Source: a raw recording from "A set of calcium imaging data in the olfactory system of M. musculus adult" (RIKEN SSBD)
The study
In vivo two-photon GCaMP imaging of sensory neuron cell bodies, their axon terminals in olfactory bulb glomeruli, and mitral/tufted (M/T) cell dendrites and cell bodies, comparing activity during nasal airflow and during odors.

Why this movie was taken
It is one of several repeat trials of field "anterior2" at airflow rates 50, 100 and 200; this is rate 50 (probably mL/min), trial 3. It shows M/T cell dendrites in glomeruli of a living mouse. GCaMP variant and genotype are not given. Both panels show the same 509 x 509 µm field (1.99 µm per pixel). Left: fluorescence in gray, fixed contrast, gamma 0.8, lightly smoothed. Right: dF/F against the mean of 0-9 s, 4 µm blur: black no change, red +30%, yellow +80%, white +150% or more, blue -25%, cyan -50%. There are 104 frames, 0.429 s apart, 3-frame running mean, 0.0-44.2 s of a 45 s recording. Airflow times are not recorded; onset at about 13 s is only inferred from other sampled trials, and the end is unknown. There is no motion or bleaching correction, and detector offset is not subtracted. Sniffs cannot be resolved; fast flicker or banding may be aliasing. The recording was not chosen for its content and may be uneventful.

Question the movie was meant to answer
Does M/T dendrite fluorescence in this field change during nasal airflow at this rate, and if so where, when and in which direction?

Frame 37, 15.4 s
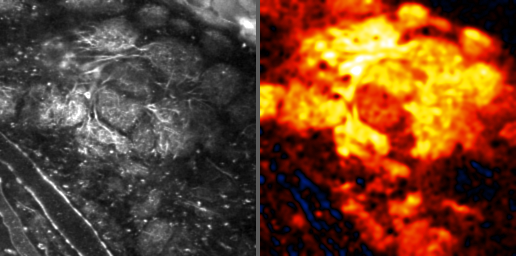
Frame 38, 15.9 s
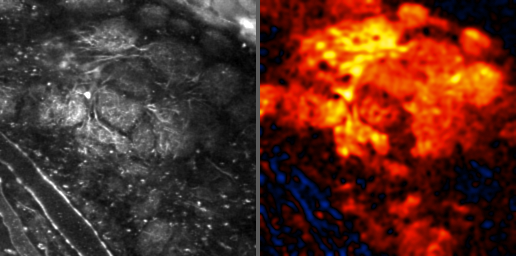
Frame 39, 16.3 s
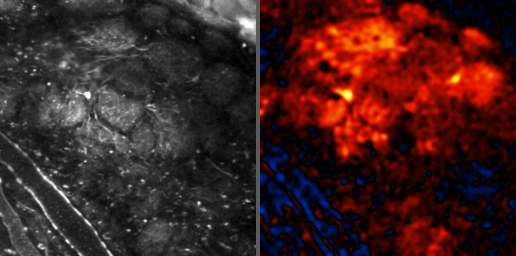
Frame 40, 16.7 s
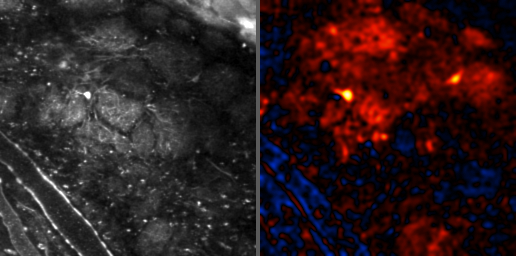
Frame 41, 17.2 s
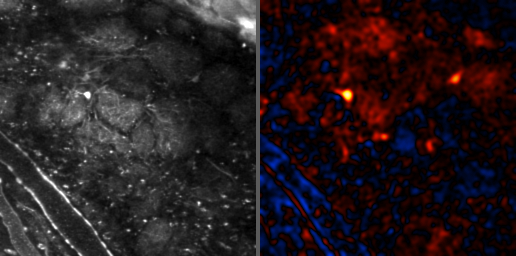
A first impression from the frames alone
A patch that dips during the common excitation may be the one that becomes active after airflow. At 15.0-17.2 s, while most M/T dendrites are excited or still clearing calcium, sparse neuropil beside the thin process sits below its mean. Weaker dips recur there at about 22-24 s. At about 28-34 s a glomerulus-sized patch at nearly the same position becomes active, in bouts. The notes describe the late activity but treat the early dip only as slight dimming of sparse tissue. If it is one glomerulus, the order (little excitation, suppression during probable airflow, activity afterwards) suggests inhibition followed by rebound, or receptor input that falls during flow and returns after it. The dip is small, and the overlap is judged by eye.

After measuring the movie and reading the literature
A glomerulus quiet during airflow, active afterwards
In six of six trials in one imaged field, one glomerulus-sized patch of a mouse's olfactory bulb dimmed slightly below its resting level while air was probably blown through the nose, then brightened above rest a few seconds after the air probably stopped; whether the first causes the second is untested.

Nasal airflow excites most mitral/tufted dendrites in this field, but one dim patch beside a thin process behaves differently. The first reader judged by eye that an early dip and a later rise overlap. They do, in 6 of 6 movies, all of one field. The patch averages -6 to -9% at 17.6-24 s and +7 to +15% at 27.5-34 s; without the process the result stands. The solid dip comes later than described: at 15-17.2 s it is weak or absent outside the main movie.

What could not be tested comes first. There is no stimulus or breathing trace, no trial without flow, no varied duration and no input signal. Flow timing, cause and mechanism are inferred.

The two phases share tissue. Rise and dip maps from separate sets of movies overlap nearly three times more than expected. In each movie, none of 1494 displaced masks matches both the patch's dip and its rise. Either half alone is less special: up to 10 masks dip as much and up to 59 rise as much. Pre-flow fluctuations outline the same region, so it is probably one glomerulus with ongoing activity.

Artefacts are unlikely but not excluded. A large vessel darkens over the same seconds, more than the patch, but it scales with flow and the patch does not. Lateral shifts are under half a pixel; the process dips more deeply, so a small focus effect is possible there. The running mean smears about 1.3 s, too little to make the trough. Amplitudes are relative because offset is unknown.

At 100 and 200, neighbouring dendrites half-fall at 24.0-24.5 s in 3 of 3 movies, which probably marks flow end; the patch then recovers. Suppression during flow with activity afterwards fits best.

Rebound is not supported. Dip depth does not predict the rise in six trials, and the rise comes 3-6 s after inferred flow end. Patch Q and glomerulus A rise late in 6 of 6 with little or no dip, while glomerulus S dips in 4 of 6 without rising. A shared late drive, such as changed breathing, explains this at least as well. Lateral inhibition and reduced receptor input cannot be separated; PMC8059884 found that suppressed M/T calcium nearly always accompanies reduced glutamate.

The likely source, Iwata et al. 2017, was unreachable, and the record has no text. The nearest paper opened, PMC3578271, shows continuously active juxtaglomerular neurons inhibited by odor, 4 of 7 with rebound. What remains new is one such patch of M/T neuropil under airflow. Recorded breathing, varied flow duration and glutamate imaging would decide.

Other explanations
1. Separate late drive shared by several glomeruli (changed breathing, ambient odor, other input), about 55% for the late phase. For: patch Q is excited by +51 to +69% at onset, averages only -4 to +6% at 17.6-24 s, yet rises late by +9 to +26% in 6/6 and more than P in 4/6. Glomerulus A does not dip (+1 to +29%) but is +4 to +21% late in 6/6. Glomerulus S dips in 4/6 (-4 to -10%) with late change of only -2 to +2% in those four. So a dip is neither needed nor enough. Against: P and Q late frame-to-frame changes correlate weakly (r -0.10 to 0.39).
2. Less receptor input to P during flow, about 40% for the dip, versus lateral inhibition, also about 40%. Not separable here. PMC8059884 makes reduced input a serious candidate.
3. Hemodynamic darkening or dilation, about 10% for the dip. For: the large vessel, left out of the mask test, darkens over the same seconds by -11 to -28%, more than P. Against: it darkens more at higher flow and P does not; dark tissue near P changes by only -5 to +17%.
4. Displacement or focus, about 5-10%. For: the thin process dips more than P (-10 to -16%), and fine structure around P falls to 0.94 gain in two movies. Against: lateral shift <=0.4 px, and P still dips in 6/6 without the process.
5. The early rise (+7 to +18%) may be true excitation or surround contamination; it peaks within one frame of the surround. Undecided.

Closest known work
Nearest: PMC3578271 (opened, passages). INHIBITED juxtaglomerular neurons lower calcium during odor; all 7 recorded were continuously active and 4/7 rebounded above prestimulus firing at offset. Same: ongoing activity, suppression, activity above rest afterwards. Differs: odor, cell bodies, prompt rebound with spikes recorded. Left as new: the sequence in M/T neuropil with nasal airflow and no added odor, one patch in one field.
PMC8059884 (opened, passages): suppressed M/T calcium nearly always accompanies reduced glutamate. Odor; input measured.
PMC13116878 (opened, passages): glomerulus-specific basal activity partly driven by airflow; mentions inhibited glomeruli. No such sequence in passages read.
PMC4219419 (opened, passages): mitral cells occasionally show off-responses; none detected in external tufted cells. Odor.
PMC3610170 (opened, passages): sniff bursts at odor offset can produce apparent responses; supports rival 1.
PMC8127944 (opened, passages): cites inhibition-induced rebound in tufted cells. Odor plumes.
PMC3027679 (opened, passages): tested deodorized flow rate on rat M/T spontaneous activity.
PMC12506969 (opened, passages): airflow discrimination; no such glomerulus in passages read.
PMC6596515 (Wu 2017) and PMC4633092: tried, not in the open collection.

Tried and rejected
Could projection, averaging or excerpting have made it? Each file is a single-plane 3-frame running mean: this smears time by about 1.3 s and cannot make a 6-8 s trough, but it blurs the 15-17.2 s part, which I do not rely on. The maps in checks average movies; a check repeats the test in each movie without averaging across movies. My earlier result that none of 1925 masks dips as much came from smoothed averages over six movies, where lasting excitation at 100/200 hides dips elsewhere; single movies at 50 and 100 have up to 10 such masks, so I withdraw the dip-alone claim. In a check, 10 of 1925 masks also rose at least as much.
Eye-judged overlap only: rejected. Lateral motion: rejected. Hemodynamics as main cause: disfavoured. Dip as return from a high baseline: P is below its own pre-flow minimum in 9-16 of 16 frames in 6/6. Dip predicting rise: not found, n = 6. Block correlation over the field (Spearman -0.34) is mostly driven by strongly excited glomeruli. Near-duplicate frames in 100_3 (indices 89-90) lie outside the dip and late windows. A check returned no output and was rerun as a check.

